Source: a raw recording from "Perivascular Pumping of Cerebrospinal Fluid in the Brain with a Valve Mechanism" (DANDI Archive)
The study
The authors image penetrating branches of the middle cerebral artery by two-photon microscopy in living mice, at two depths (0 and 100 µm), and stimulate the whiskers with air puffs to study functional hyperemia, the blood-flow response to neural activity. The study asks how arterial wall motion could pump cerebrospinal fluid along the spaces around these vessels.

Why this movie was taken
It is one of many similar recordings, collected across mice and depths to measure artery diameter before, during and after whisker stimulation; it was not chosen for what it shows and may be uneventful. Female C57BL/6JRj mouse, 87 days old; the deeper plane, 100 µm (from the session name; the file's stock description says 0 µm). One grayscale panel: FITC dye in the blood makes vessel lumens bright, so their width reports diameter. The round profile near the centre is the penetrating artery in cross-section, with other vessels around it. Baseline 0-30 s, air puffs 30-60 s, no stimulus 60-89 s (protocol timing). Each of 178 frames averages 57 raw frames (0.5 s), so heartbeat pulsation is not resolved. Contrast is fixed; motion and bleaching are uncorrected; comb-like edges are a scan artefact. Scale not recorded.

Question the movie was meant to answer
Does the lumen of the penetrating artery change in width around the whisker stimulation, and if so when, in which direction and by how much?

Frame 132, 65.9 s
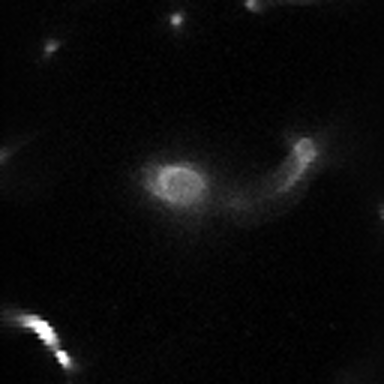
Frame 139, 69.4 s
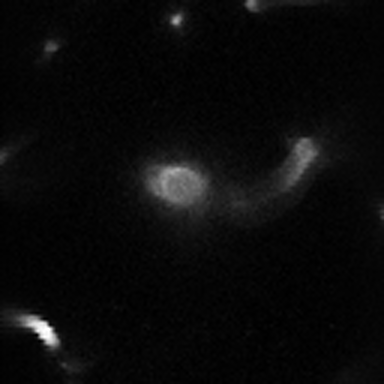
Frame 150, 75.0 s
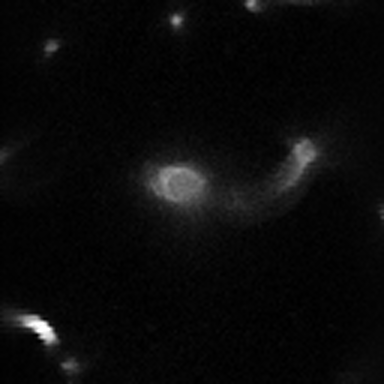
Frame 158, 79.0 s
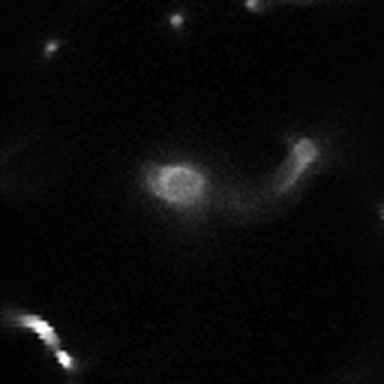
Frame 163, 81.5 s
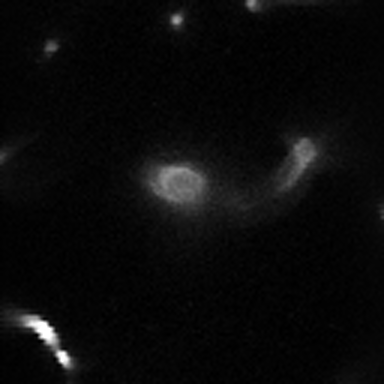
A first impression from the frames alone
A dye-excluding body lodges in a capillary for about 9-10 s, creeps forward at constant length, then is released suddenly. Seen: plasma signal in the gap and shorter stretch is almost lost between 68.9 and 69.4 s while the longer stretch stays bright. The dark zone keeps its length and moves toward the longer stretch by about half that length. Plasma signal returns behind it, and the block clears between 78.5 and 79.0 s. Known: leukocytes can plug cortical capillaries and cause transient stalls. Inference: the arrest, creep and snap release fit one deformable cell, probably a leukocyte, passing a tight point. A compact red-cell cluster or a platelet plug could look the same. The creep also suggests which way blood flows in this capillary.

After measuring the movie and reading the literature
A slow-moving plug blocks one brain capillary
In one mouse brain capillary, a dye-excluding body, possibly a single white blood cell, blocked the dye signal for about 9.6 seconds, crept forward at nearly constant length, and cleared within about one half-second frame.

What could not be tested comes first: nothing labels the blocking body, the raw 113 Hz frames were unavailable, and the source paper could not be found. Cell type, cause and complete flow stop are untested. This is one event in one capillary, in 1 of 6 movies.

That event is real. The shorter stretch of the capillary falls from 110% to 12% of baseline in two half-second frames, stays dark through frames 139-157 (9.6 s), and is normal by frame 159. The longer stretch and the artery stay steady, the picture moves less than a pixel, and the abrupt change is confined to that corner.

The dark zone travels. Both edges move toward the longer stretch at about 1 display pixel per second, with length 21-22 pixels for 14 frames and about 10% more in the last five. A zone that only faded would have shrunk to 16 pixels midway; this one did not. Averaging and enlargement cannot produce the block, but the lengthening is below one raw pixel and the creep is only 3-4 raw pixels, so the fine detail deserves caution.

Some measurements speak against a simple rigid body. Its front keeps 20-30% of the signal, the dye behind it overshoots, and a rigid shift fits 3 of 4 tested frames but not frame 154. A few other small vessels also vary during the window.

The best explanation is a transient capillary stall, probably one leukocyte squeezing through; a packed group of red cells is a serious rival. Flow direction from short to long stretch is inferred from the creep and the refilling behind.

Dropouts also occur in other vessels of this mouse: three in the left-edge vessel of this movie, with one still blocked at the end, and some in 2 of 5 other movies, both from the same mouse. The same capillary did not block again in the one movie that re-images it. No comparable event appears in three movies from other mice, which show different vessels. Constant-length creep is seen in 1 of 1 plug with both edges in view; elsewhere it could not be tested.

The dataset record is about artery diameter and does not mention stalls. Transient stalls are well known: about 0.5% of capillaries are blocked in wild-type cortex, and labelled neutrophils have been caught stalling at 2 Hz (PMC11537984). Most last under 8 s (PMC10495839). Only the constant-length creep was not found in the passages read, and one unlabelled event cannot establish it. The timing after the air puffs cannot be tied to stimulation.

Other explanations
1. Packed red-cell train or aggregate (about 0.27). For: excludes dye; residual 20-30% at the front and late lengthening suit several cells; about half of blocks in PMC11537984 were without neutrophils or monocytes. Against: no plasma gap seen in the 21 px body, but 0.5 s averaging would hide small ones only if cells moved.
2. Platelet or fibrin plug (about 0.08). Against: creep and release without remnant.
3. Pericyte or wall constriction (about 0.04). Against: onset and release in one to two frames; a travelling zone, not a fade.
4. Focus shift, drift, bleaching or splicing (about 0.02). Against: shift under 1 px and neighbouring stretch unchanged.
5. Within the leukocyte reading, crawling against flow (about 0.05). Against: refilling behind and forward exit.

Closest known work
PMC11537984 (opened), nearest. Two-photon imaging of dye-filled plasma, single plane at 2 Hz to catch stall onset and offset; labelled neutrophils and monocytes; neutrophils stall in lumens smaller than the cell; 0.47% of capillaries blocked in wild type, 5.2% in AD mice. Same: transient dye-excluding block at the same frame rate. Differs: labelled cells, mainly AD mice. Left as new: only the constant-length creep with late lengthening, not described in the passages read; its supplementary videos were not seen and may show it.
PMC10495839 (opened): most stalls in mouse cortex last under 8 s; neutrophils suggested, not tested, for longer ones. Plug motion not in the passages read.
PMC12340613 (opened): stalls lower capillary oxygen.
PMC13334891 (opened): review; up to 3% of capillaries stalled in healthy cortex; leukocytes in healthy controls, red cells in diabetic mice.
PMC8962364 (opened): stalls and leukocyte plugging after pericyte loss.

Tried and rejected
Focus shift, drift, bleaching, splicing, saturation as causes. A fading, unmoving zone (crossfade control). One shared pressure release for both plugs: main clears at 158, left-edge vessel at 160-161, onsets 14 frames apart. Artery dilation as trigger: artery area peaks at 1.37 in frame 94, is 1.02-1.07 in frames 121-138 and 0.95-1.03 during the block; one event cannot test a link. Repetition in the same capillary: not found. Raw-frame kymograph: not possible.
Processing: 3x bicubic enlargement makes one raw pixel 3 display pixels, so the 9-11 px creep is 3-4 raw pixels and the 10% lengthening (about 2 px) is below one raw pixel. 0.5 s averaging can hide fast to-and-fro movement and single red cells but cannot create a 9.6 s block. The single plane cannot show what happens above or below.

